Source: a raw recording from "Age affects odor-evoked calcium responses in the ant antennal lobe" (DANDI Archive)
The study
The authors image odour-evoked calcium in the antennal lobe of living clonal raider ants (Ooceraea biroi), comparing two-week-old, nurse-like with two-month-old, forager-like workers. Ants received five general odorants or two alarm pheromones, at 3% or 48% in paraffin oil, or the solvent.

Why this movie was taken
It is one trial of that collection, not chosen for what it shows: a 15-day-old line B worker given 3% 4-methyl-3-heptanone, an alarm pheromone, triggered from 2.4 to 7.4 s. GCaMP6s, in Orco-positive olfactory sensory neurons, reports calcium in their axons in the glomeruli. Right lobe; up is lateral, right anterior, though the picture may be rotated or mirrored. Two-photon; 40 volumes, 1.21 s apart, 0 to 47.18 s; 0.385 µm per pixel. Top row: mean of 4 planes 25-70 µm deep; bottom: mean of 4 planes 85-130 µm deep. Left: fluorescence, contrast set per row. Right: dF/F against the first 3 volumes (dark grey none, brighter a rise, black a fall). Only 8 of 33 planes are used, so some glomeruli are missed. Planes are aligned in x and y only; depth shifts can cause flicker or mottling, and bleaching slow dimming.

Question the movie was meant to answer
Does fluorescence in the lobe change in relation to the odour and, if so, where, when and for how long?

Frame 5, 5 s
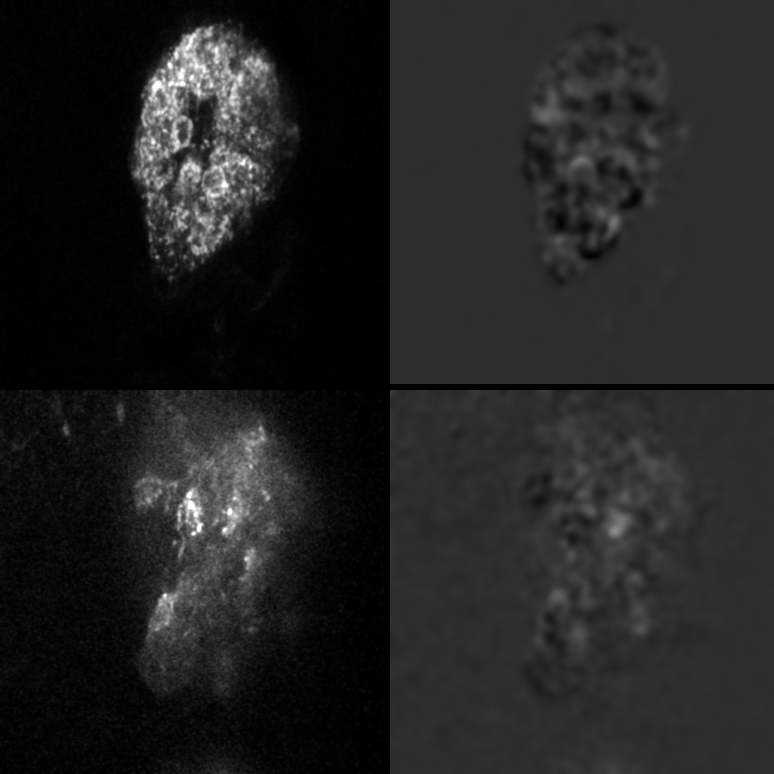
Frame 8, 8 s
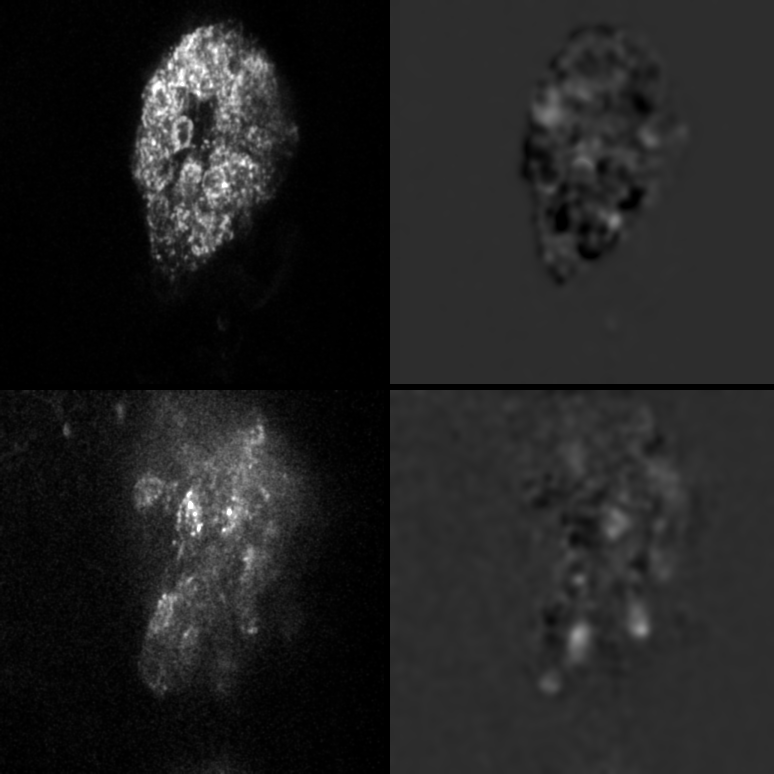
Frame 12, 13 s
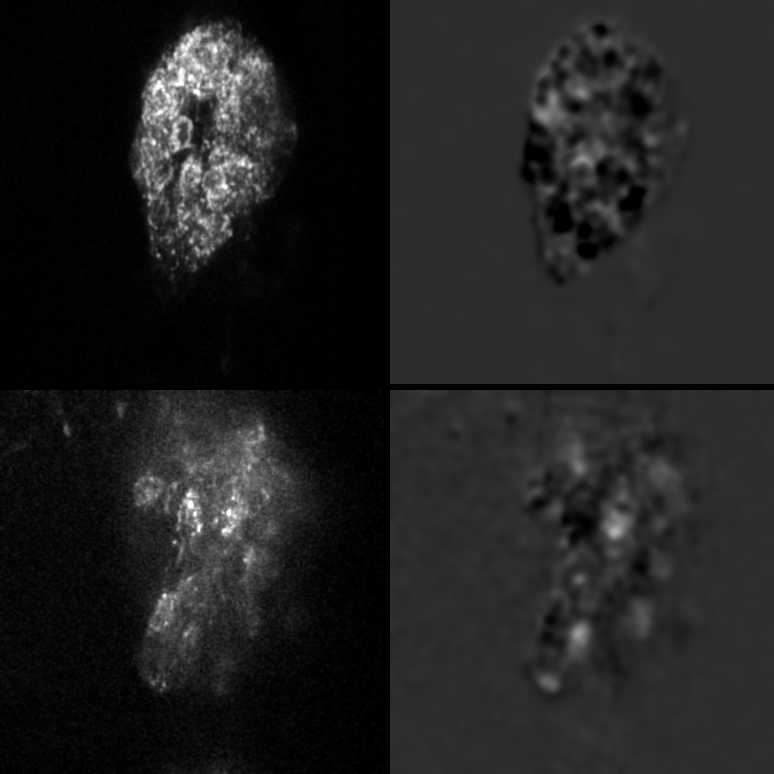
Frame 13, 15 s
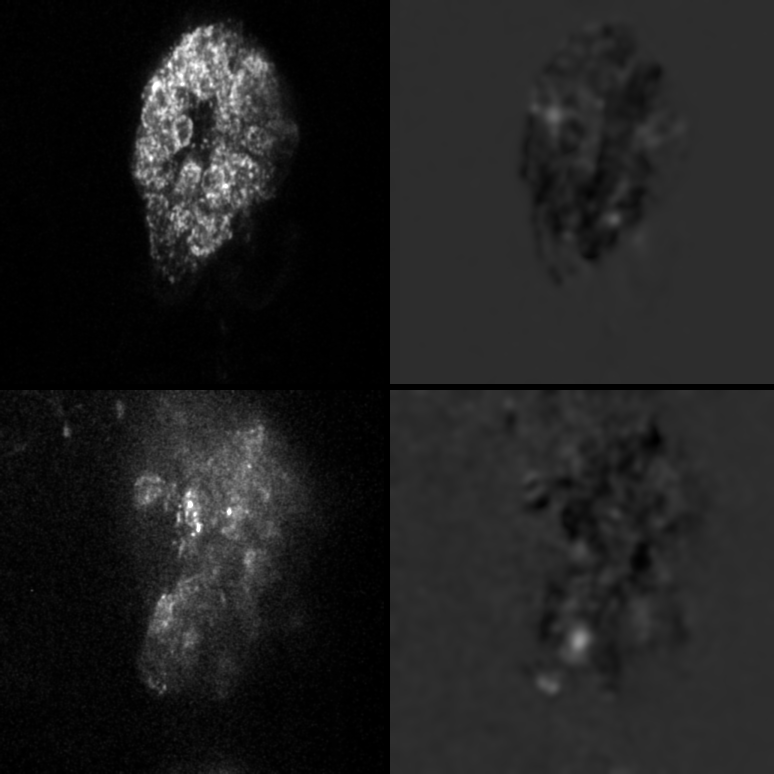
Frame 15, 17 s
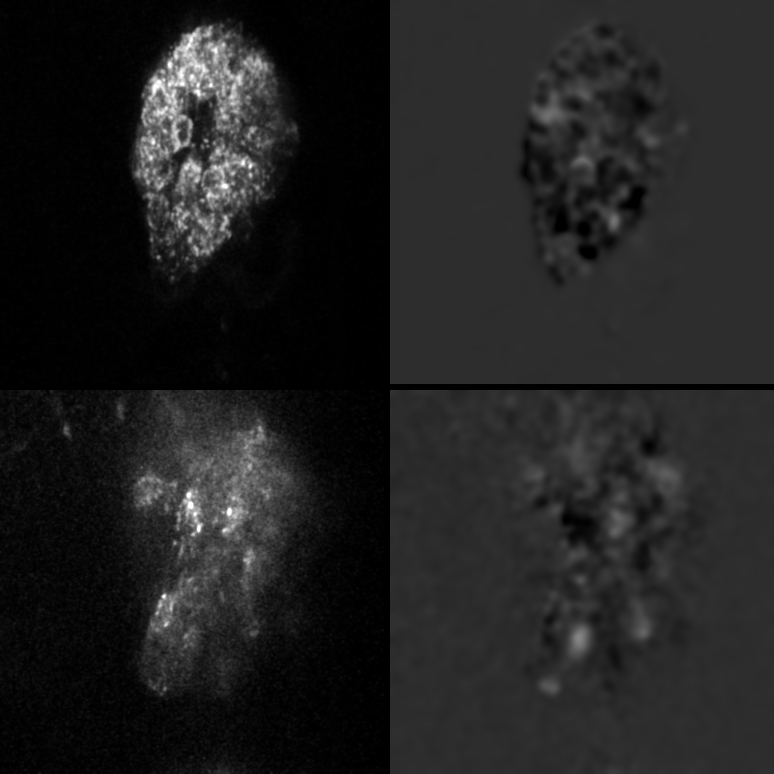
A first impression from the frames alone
A slow, sparse rise that peaks after the odour and leaves a tail of tens of seconds. Seen: this patch is flat through the three baseline volumes. It rises by about 5% at 3.6 s and 16% at 5 s, crests near 55% about 2 s after odour offset, and is still about 15% up at 47 s. It remains bright at 15-16 s and 30-31 s, when the shallow glomeruli are close to their starting appearance and the neighbouring candidate cluster is at baseline. Known: GCaMP6s decays over roughly a second or a few seconds, so the indicator alone should not hold a tail this long. Inference: the sensory terminals may keep being driven, by odour retained in the sensilla or by persistent receptor-neuron firing, or they may clear calcium slowly. A prolonged presynaptic signal could keep an alarm cue active after the plume has passed. Lasting local displacement could contribute to the plateau.

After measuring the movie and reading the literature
One ant's smell-nerve signal outlasts the odour
After a five-second puff of alarm scent, a small patch in an ant's brain where smell nerves end stayed bright for at least 20 seconds after the puff, but this lasted that long in only one of four alarm-scent trials, and an ordinary odour left lasting signals too, so it is not shown to be special to alarm.

What cannot be tested comes first. No solvent trial, odour measurement or spike recording is available here, and the movie averages 4 planes without depth tracking. The cause of any lasting signal is therefore open.

What is seen: in one trial of one young ant, a patch of smell-neuron endings is flat for three volumes, rises with the alarm pheromone, doubles about 2 s after the odour ends and falls slowly, with half-decay near 28 s. The first reader's description holds; his percentages are about half the linear ones because the panel damps dim pixels.

Depth motion is the main doubt. Twice, at 14.5-15.7 s and 30-33 s, the tissue comes back near its starting appearance. The neighbouring cluster returns to baseline while the patch stays up 65-86% and then 46-52%. Ranking volumes by the deep planes alone gives the same answer: at 28-33 s no other site of 557 has as large a local excess, and tissue just below is flat. Against this, shifting the region 5 pixels cuts the late value to 28-41%, a moving-maximum measure gives about 30%, and the bright centre moves with the brain. A tail to 33 s is well supported; its size is not, and the last 10 s are out of focus.

The repeats narrow the claim. The pheromone signal persists at 28-33 s in 1 of 4 trials and 1 of 3 ants. The same ant's other pheromone trial responds at the same place, is weaker but still up at 18-24 s, and is at baseline by 28-33 s. A second young ant responds with a marginal tail at 18-24 s; a third shows no clear response. 3-hexanone, a general odorant, leaves a signal at 28-33 s in 2 of 2 movies: at the same place in the same ant, though much of the surround is raised too, and at a different, partly saturated glomerulus in an old ant. Places are matched by position, not identity.

So a lasting signal is neither regular for the pheromone nor special to it. Inference: lingering odour or slow calcium handling in the terminals is most likely, with continued firing possible and some displacement probably mixed in. In flies about a quarter of axon responses are prolonged, and a 5 s odour adds a slow store-dependent component. The source paper mentions slow decline only for 3-hexanone in one glomerulus of old ants; its plotted traces and the earlier ant paper could not be checked. What is left as new is one longer example in an ant. 'Keeping an alarm cue active' is untested.

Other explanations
Rivals for the tail; all causes are inference.
1. Lingering odour (delivery line or antenna): about 35%. For: tails occur with both odours. Against: spots in one trial decay at different rates (3-hexanone tau 13 s and 25 s), which receptor affinity could also produce; the same-ant pheromone repeat is shorter. Needs a photoionisation trace.
2. Slow presynaptic calcium or indicator buffering: about 30%. For: a 5 s odour recruits a store-dependent component in fly receptor-neuron terminals. Against: same ant and odour gave different tail lengths.
3. Persistent receptor-neuron firing: about 12%. Needs spikes; not tested.
4. Depth motion or displacement as the main cause: about 18%. It explains the bright/dark cluster, the flicker of the anterior spot, and may supply part of the patch's plateau, most of all after 35 s. Against: focus-matched windows; flat tissue below.
5. Bleaching or drift: about 2%. The deep lobe mean stays between 0.91 and 1.06 of baseline, and a ring subtraction makes the excess larger.
6. A pheromone-specific lasting signal: about 3%. Against: 3-hexanone tail; 3 of 4 pheromone trials without a tail at 28-33 s.

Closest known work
Nearest: PMC5960692 (opened, parts): fly receptor-neuron axon calcium, a median 27% of responses 'prolonged', most positive responses back at baseline within the 20 s recorded. Same: presynaptic signal outlasting odour. Differs: fly, 10 s odours, GCaMP1.3. Left as new: only a longer example, in one ant.
PMC11265976 (opened, source): same preparation; notes a slow decline for 3-hexanone in PGb of old ants; pheromone time courses at 48%.
PMC3226658 (opened, passages): a 5 s odour adds a store-dependent calcium component in fly terminals, with a short tail after odour. Differs: aequorin, fly.
PMC6581506 (opened, passages): fly terminal calcium is sustained during long odour although firing adapts; a slow decay outlasting the stimulus is noted for two glomeruli at some concentrations, in a figure on postsynaptic projection neurons.
PMC3414785 (abstract in search only): an odorant-degrading enzyme alters response dynamics in flies.
The source's ref. 18 was not read (the one id tried was not in the collection).

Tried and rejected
Motion as the whole tail: judged unlikely after two focus rankings. Lobe-wide brightening: rejected in the main movie, ring falling. Indicator alone: an assumed 1-4 s decay leaves under 0.4% of the peak at 30 s. Alarm specificity: not supported. Withdrawn from the first version: 'slow decay in 4 of 5' (raw fits, no ring; after ring subtraction only 2 of 5 others keep a tail at 28-33 s at any spot), a control 'just below' the patch (it lay 40 px to the left and 14 px below; a true one is now measured), and fits to zero in the other movies, unreliable where baseline falls. Averaging: the panel is a mean of 4 planes 15 µm apart, so it dilutes a one-plane glomerulus and lets a neighbour move in; it could alter size and decay shape, but is unlikely to create an odour-locked rise that survives focus matching. Frames are complete, not excerpted; x-y alignment is the provider's.

